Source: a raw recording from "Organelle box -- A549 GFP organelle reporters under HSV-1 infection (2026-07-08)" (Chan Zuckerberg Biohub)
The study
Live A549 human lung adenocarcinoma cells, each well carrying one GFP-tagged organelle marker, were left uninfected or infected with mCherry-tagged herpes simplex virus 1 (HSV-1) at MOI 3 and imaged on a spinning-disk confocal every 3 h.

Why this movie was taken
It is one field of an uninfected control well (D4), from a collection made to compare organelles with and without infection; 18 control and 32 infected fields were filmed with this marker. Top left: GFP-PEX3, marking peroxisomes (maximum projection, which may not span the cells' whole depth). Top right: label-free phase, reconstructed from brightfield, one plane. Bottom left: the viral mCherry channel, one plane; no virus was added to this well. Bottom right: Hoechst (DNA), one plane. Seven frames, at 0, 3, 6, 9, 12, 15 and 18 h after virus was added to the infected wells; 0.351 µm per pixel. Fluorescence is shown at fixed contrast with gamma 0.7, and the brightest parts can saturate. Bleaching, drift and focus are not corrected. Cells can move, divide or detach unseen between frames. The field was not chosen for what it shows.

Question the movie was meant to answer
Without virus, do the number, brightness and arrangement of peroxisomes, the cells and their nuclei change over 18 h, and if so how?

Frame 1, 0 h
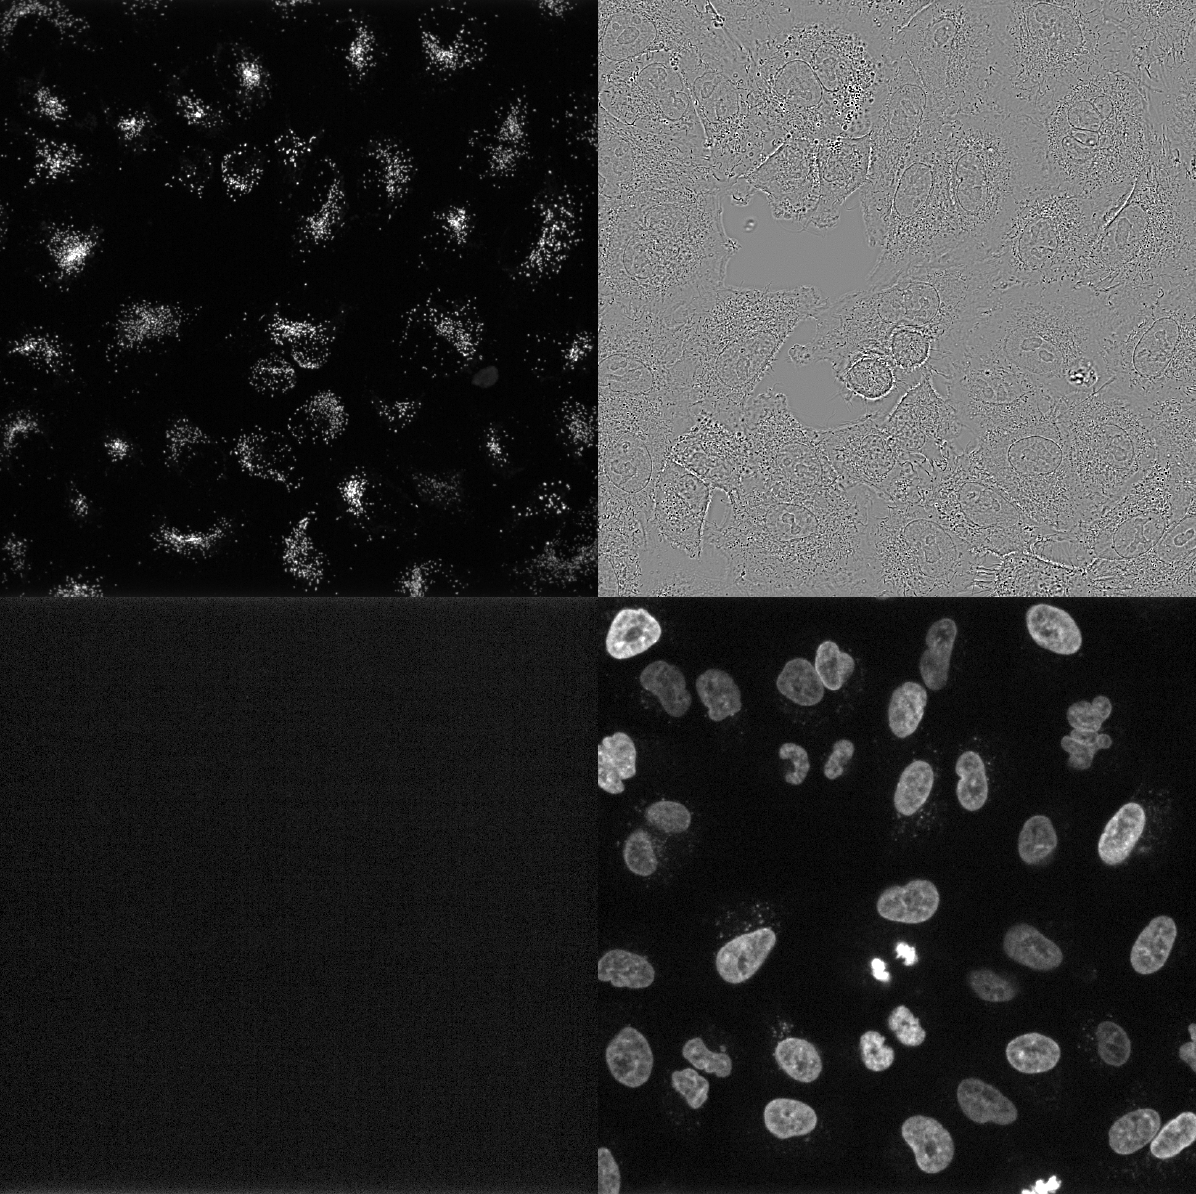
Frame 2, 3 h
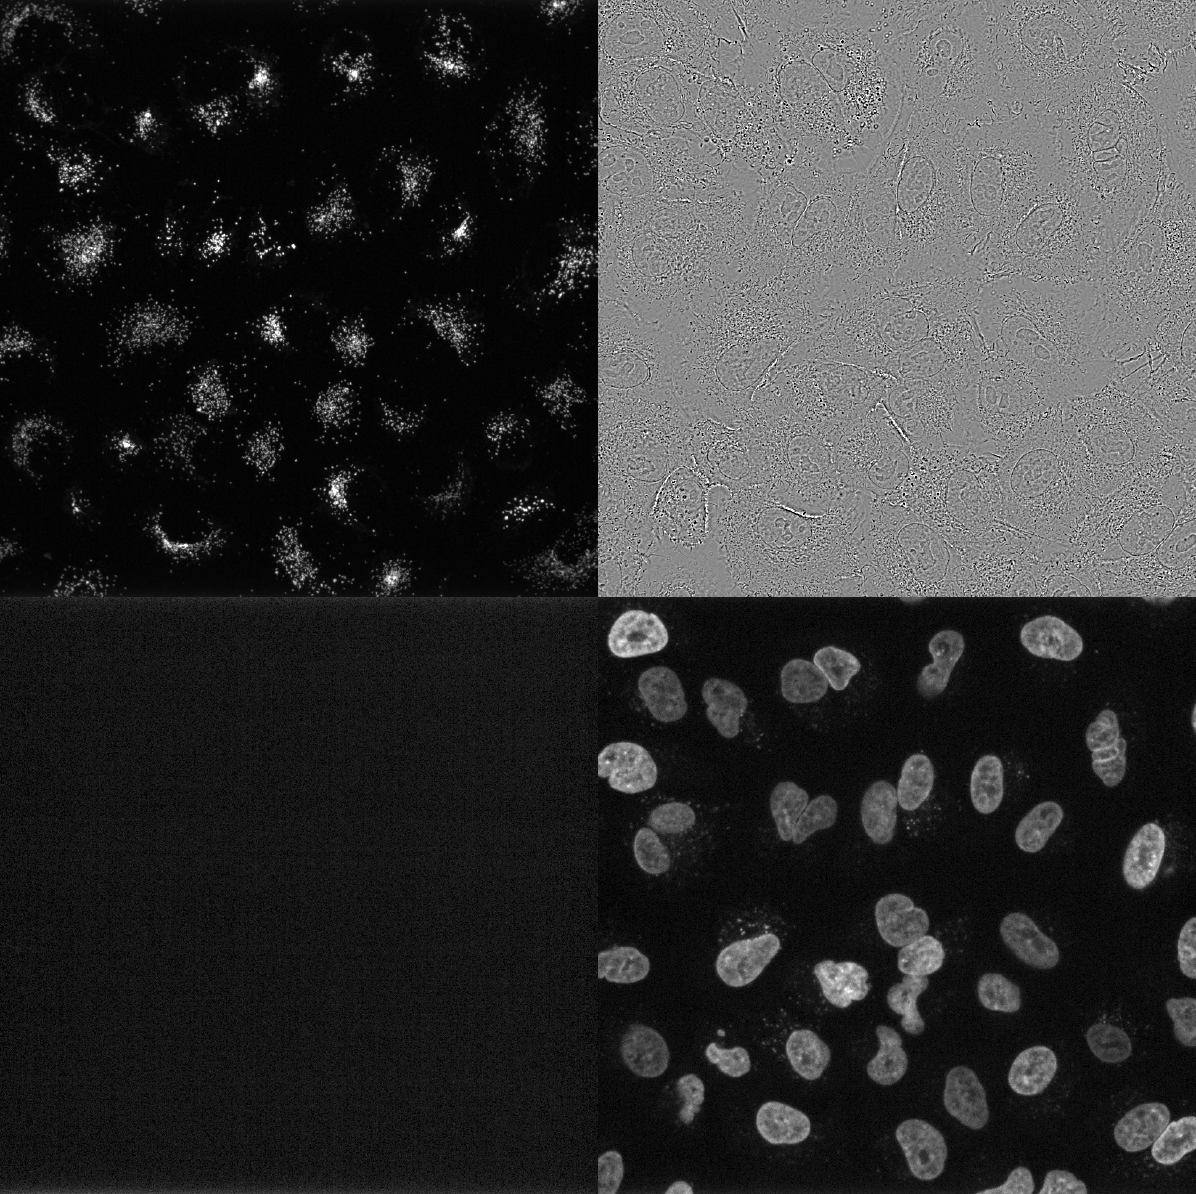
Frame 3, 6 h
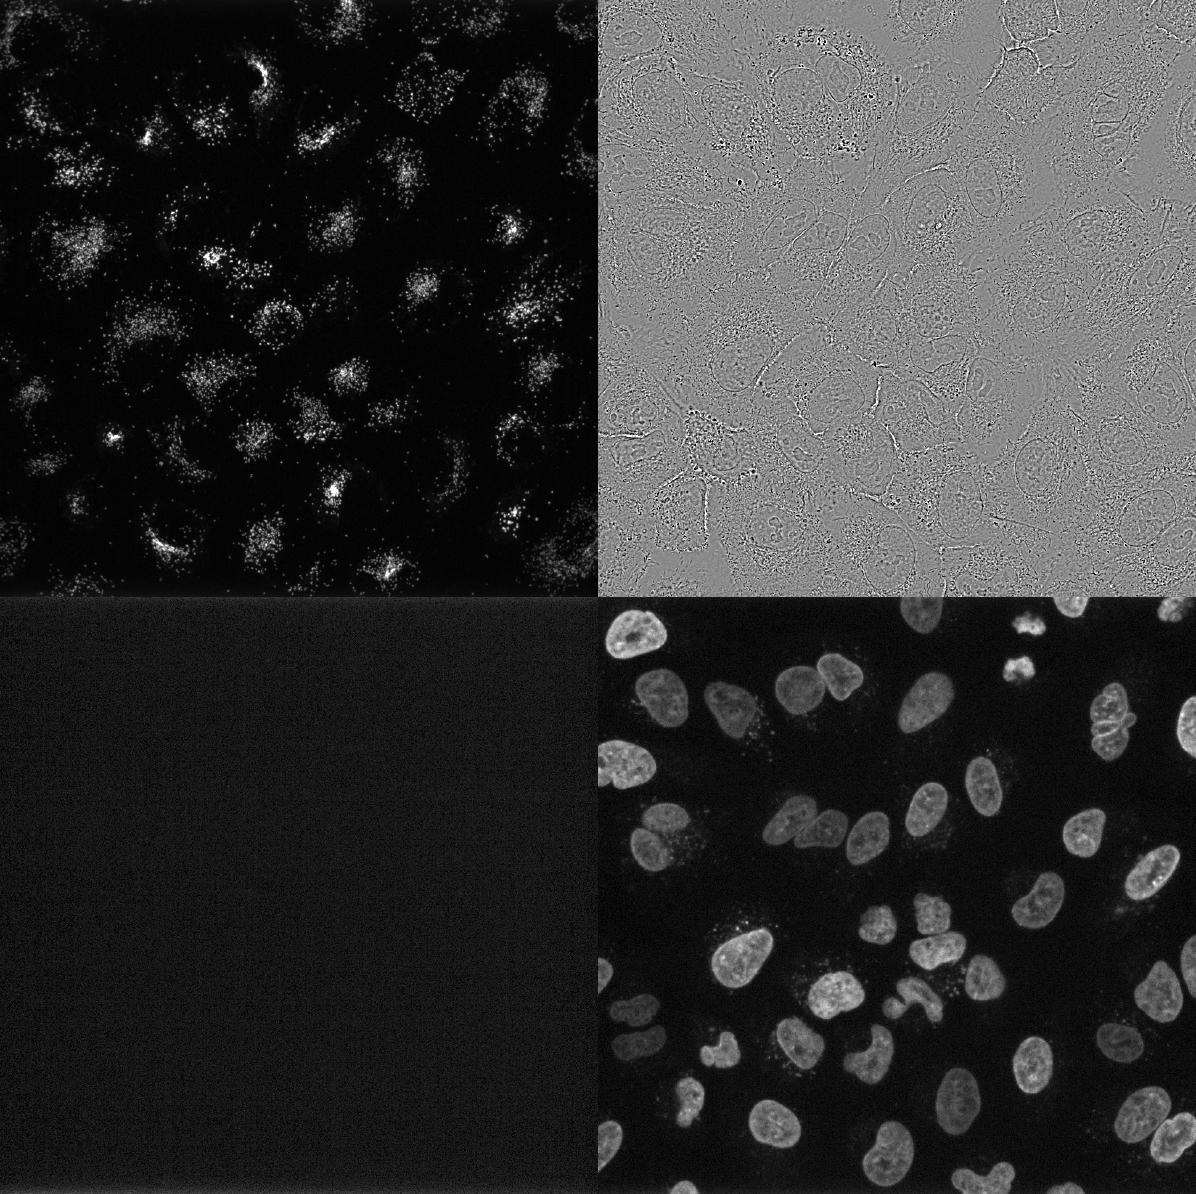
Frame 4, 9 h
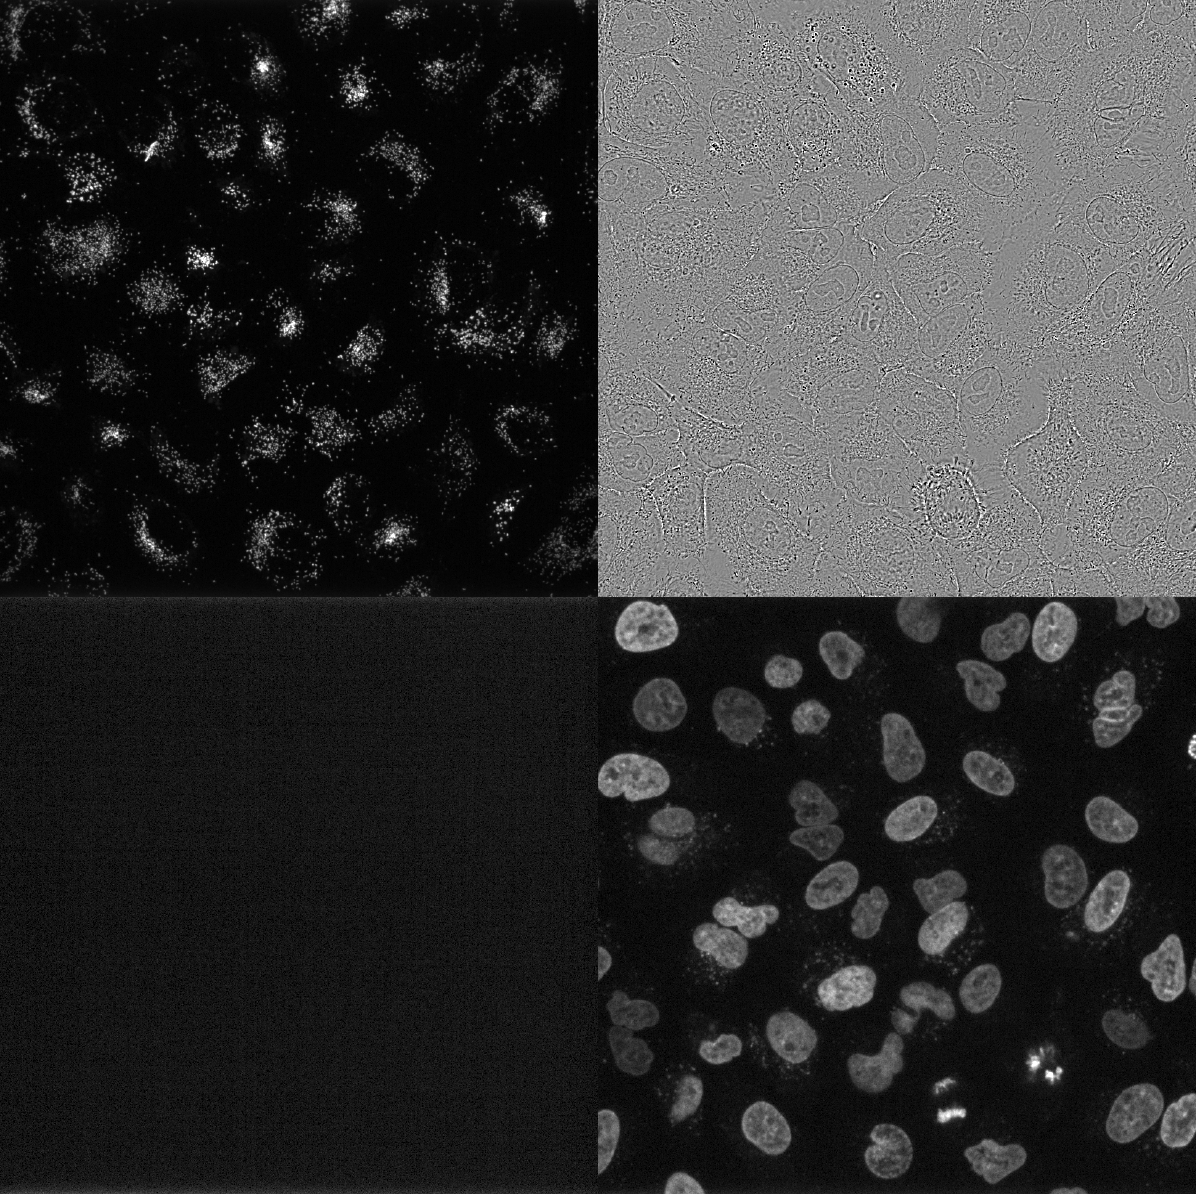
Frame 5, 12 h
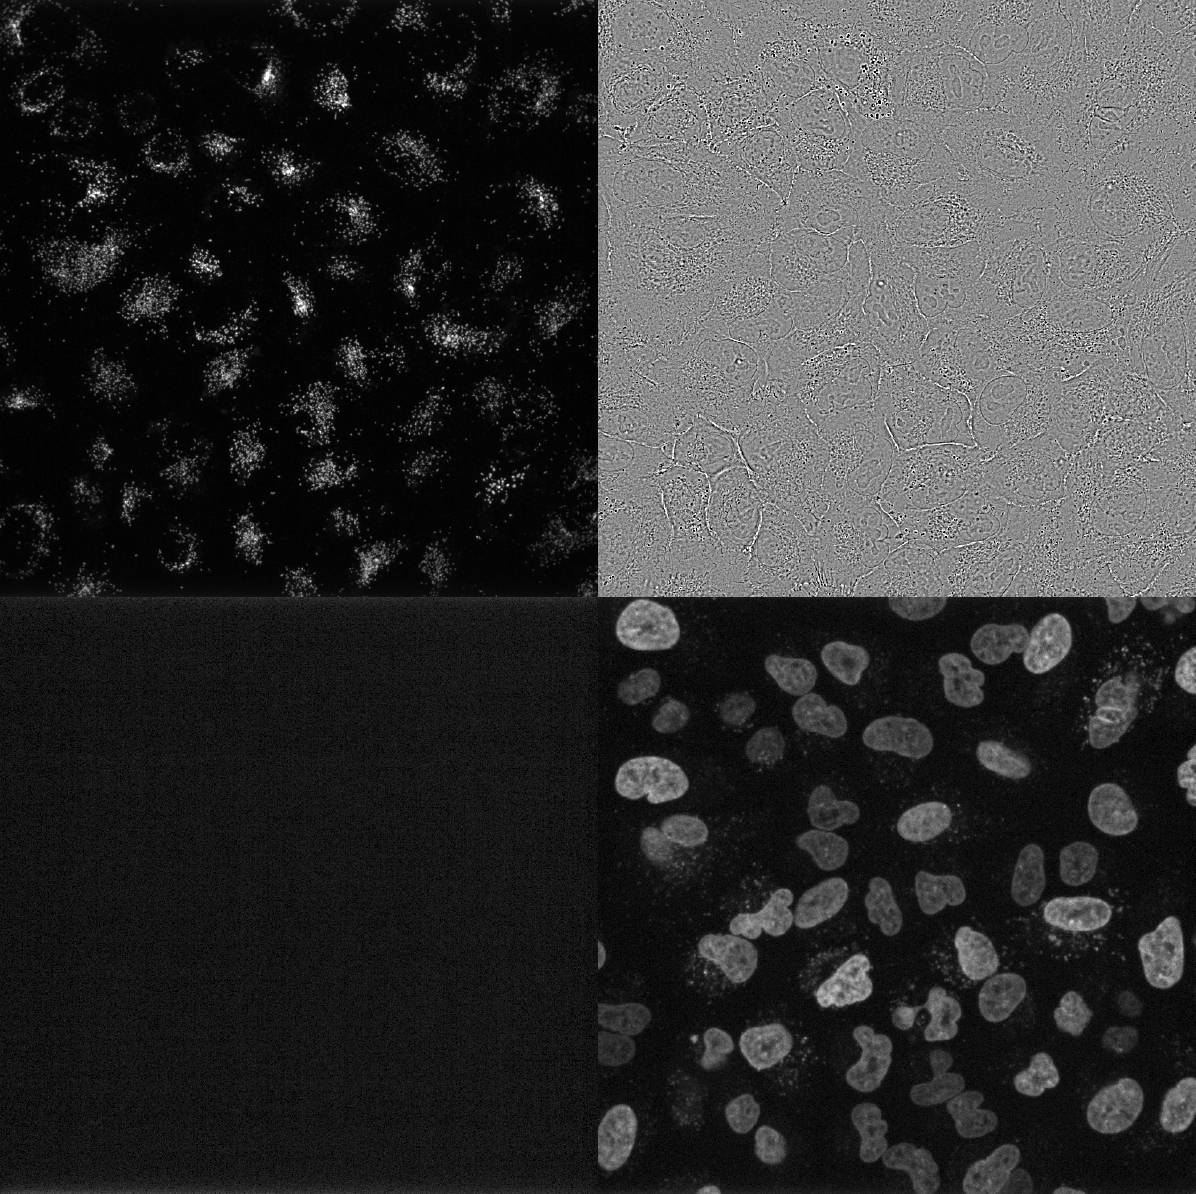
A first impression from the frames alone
Extranuclear Hoechst puncta build up as halos around particular cells, most strongly the cell that does not divide. Seen: dim Hoechst dots surround some nuclei and not others. The multilobed upper-right cell has few at 0-3 h and a dense halo by 12-18 h. The bright oval nucleus right of centre, which also stays undivided, has a clear halo from about 12 h. Many fresh daughters have few. The notes put the overall rise at about twofold, with little overlap with peroxisome dots. Known: Hoechst can label mitochondrial nucleoids, mycoplasma, cytosolic DNA, or acidic compartments that trap the dye. Inference: contamination alone would probably spread more evenly, so the cell-to-cell pattern may reflect lysosome or nucleoid load that accumulates in non-cycling cells and is diluted by division. The single plane and tracking of only a few cells limit this.

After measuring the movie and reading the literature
Stray DNA-dye dots accumulate; sister cells match
In living uninfected lung cancer cells stained with the DNA dye Hoechst, faint dots outside the nucleus roughly double per cell over 18 hours; cells that did not divide carry more on average, but 5 of 26 newly born cells in this field carry as many as a typical undivided cell, and sister cells resemble each other.

What these dots are was not tested: the movie has no organelle, mycoplasma or unstained control. What can be tested is how many there are, and in which cells.

Hoechst should mark nuclei, yet in uninfected A549 cells small dots also lie in the cytoplasm. In 4 of 4 control fields, from two wells, they increase over 18 h, 1.9-2.3 times per nucleus; in 2 of 2 HSV-1 fields they do not. They are not a fixed camera pattern and mostly not peroxisomes. Opposite-polarity controls rise too (75 to 357), so counts are approximate. About half the dots lie in a quarter of the cells at 18 h, but that was already so at 0 h.

The multilobed cell goes from 1-6 dots before 9 h to 37-51 by 12-18 h without a matching change in sharpness. It is one cell. The bright oval nucleus had its halo from the start.

The first reader proposed that dots accumulate in cells that do not divide and are diluted by division. The average agrees: 9 undivided cells have about twice the density of 26 daughters (p=0.03; 0.025-0.09 by family), a second field points the same way (p=0.04; counts p=0.10), and older daughters have more (rho 0.50). But it is not a rule. Five of 26 daughters exceed the undivided median, one having the densest halo of all, and two very bright undivided cells have few dots. In the second field no daughter of 14 has a dense halo, so this exception rests on one field.

Following six divisions shows why both can be true. In five, the two daughters together hold about as many dots as the mother or more (20 to 24 in the best case, the others small); in one they drop from 9 to 1. Division therefore mostly splits the dots rather than removing them. Sisters also match: 17 pairs in two fields are more alike than non-sisters at similar distances (p=0.03 and 0.008). They share age and focal surroundings too.

Inference: each lineage has its own level of a dye-binding pool, which grows and is shared at division. Whether that level follows nuclear dye is unresolved: it does in the main field but not clearly in the second, and division itself dims nuclei. Lysosomes, mitochondrial nucleoids, cytoplasmic DNA and mycoplasma all remain possible.

Hoechst is one optical plane, fixed contrast, gamma 0.7 inverted before measurement; it is not a projection or average. Sampling one plane can hide or exaggerate single halos, and the display and video step removes the faintest dots, but neither easily makes sisters match. The record has no paper. The nearest paper opened, PMC12270630, describes such spots without time or lineage. For users of the archive: these dots rise without virus.

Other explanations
1) Non-cycling as the main cause, division dilutes (first reader): for it, the undivided excess in 2 of 2 fields, rho 0.50 with time since birth, and splitting of dots at division; against it as sole cause, 5 of 26 dense daughters, dot-poor undivided cells and matching sisters. 0.25 as main cause, 0.7 as contributor.
2) Compartment, untested: lysosome or other acidic organelle 0.4; mitochondrial nucleoid 0.3; cytoplasmic DNA or other 0.15; mycoplasma 0.15. Protonated Hoechst is dim (PMC7674423), against simple acid trapping. Red-channel excess at dots is positive in 12 of 12 control frames but tiny (0.36-1.6 units, 1.6-4.3 SE; 5-15% of dots in the top 5% of red pixels), so at most a minority are autofluorescent. Mycoplasma: few dots far from nuclei at 0 h (0.4 vs about 1.45 per 1000 px near them), but 3.9 at 18 h in only 3,081 px, about as dense as near nuclei, so not excluded.
3) Peroxisome overlap or GFP bleed: local GFP above displaced controls in 9 of 12 control frames but by 2 SD or more in only 2; mostly not, though a small overlap remains possible; GFP is a projection and Hoechst one plane.
4) Focus and crowding: one plane samples only part of each cell, and more cells per area raise density; per-nucleus counts still rise 1.9-2.3x. Density is unrelated to edge sharpness with tight masks (rho 0.05, p=0.79); with loose masks that swallowed halos it was -0.66.

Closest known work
Nearest opened: PMC12270630 (passages opened): extranuclear Hoechst spots in cultured cells can be cytoplasmic DNA or mycoplasma and are hard to tell apart. Same kind of spot; differs in having no time course or division history. Left as new: hours-long rise per nucleus and similarity of sisters. 
PMC11468280 (passages opened): days of live Hoechst 33342 imaging at 4x; passages found do not describe dots per cell. PMC7674423 (passages opened): pH-dependent Hoechst fluorescence, bacteria and liposomes. PMC6143240 (passages opened): live DNA dyes label mitochondrial nucleoids; mainly SYBR Gold. PMC6123973 (opened, no matching passage): live DNA content. Not opened: PMC5113006 (ABCG2 heterogeneity), PMC8836802 (unequal lysosome inheritance in neural stem cells; the pairs here are alike instead).

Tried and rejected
Loose nuclear mask absorbed halos; replaced. GFP overlap: mostly negative. Red autofluorescence: tiny. Thresholds 8, 18, 25 and rings of 15, 35 px: per-cell p 0.012-0.027, per-family p 0.025-0.088. Brightness-adjusted test: over-adjusts, since division lowers brightness. First sister test by shuffling (p=0.0006) ignored distance; replaced by near non-sisters. Pairs A and B, both in division at 0 h, could be exchanged between 0 and 3 h; all four have above-median density for daughters (4.0-9.2) either way. Tracking by hand at 3 h gaps; some families placed by appearance. C_4_3 measured, not viewed; 14 of 18 control fields were not opened.

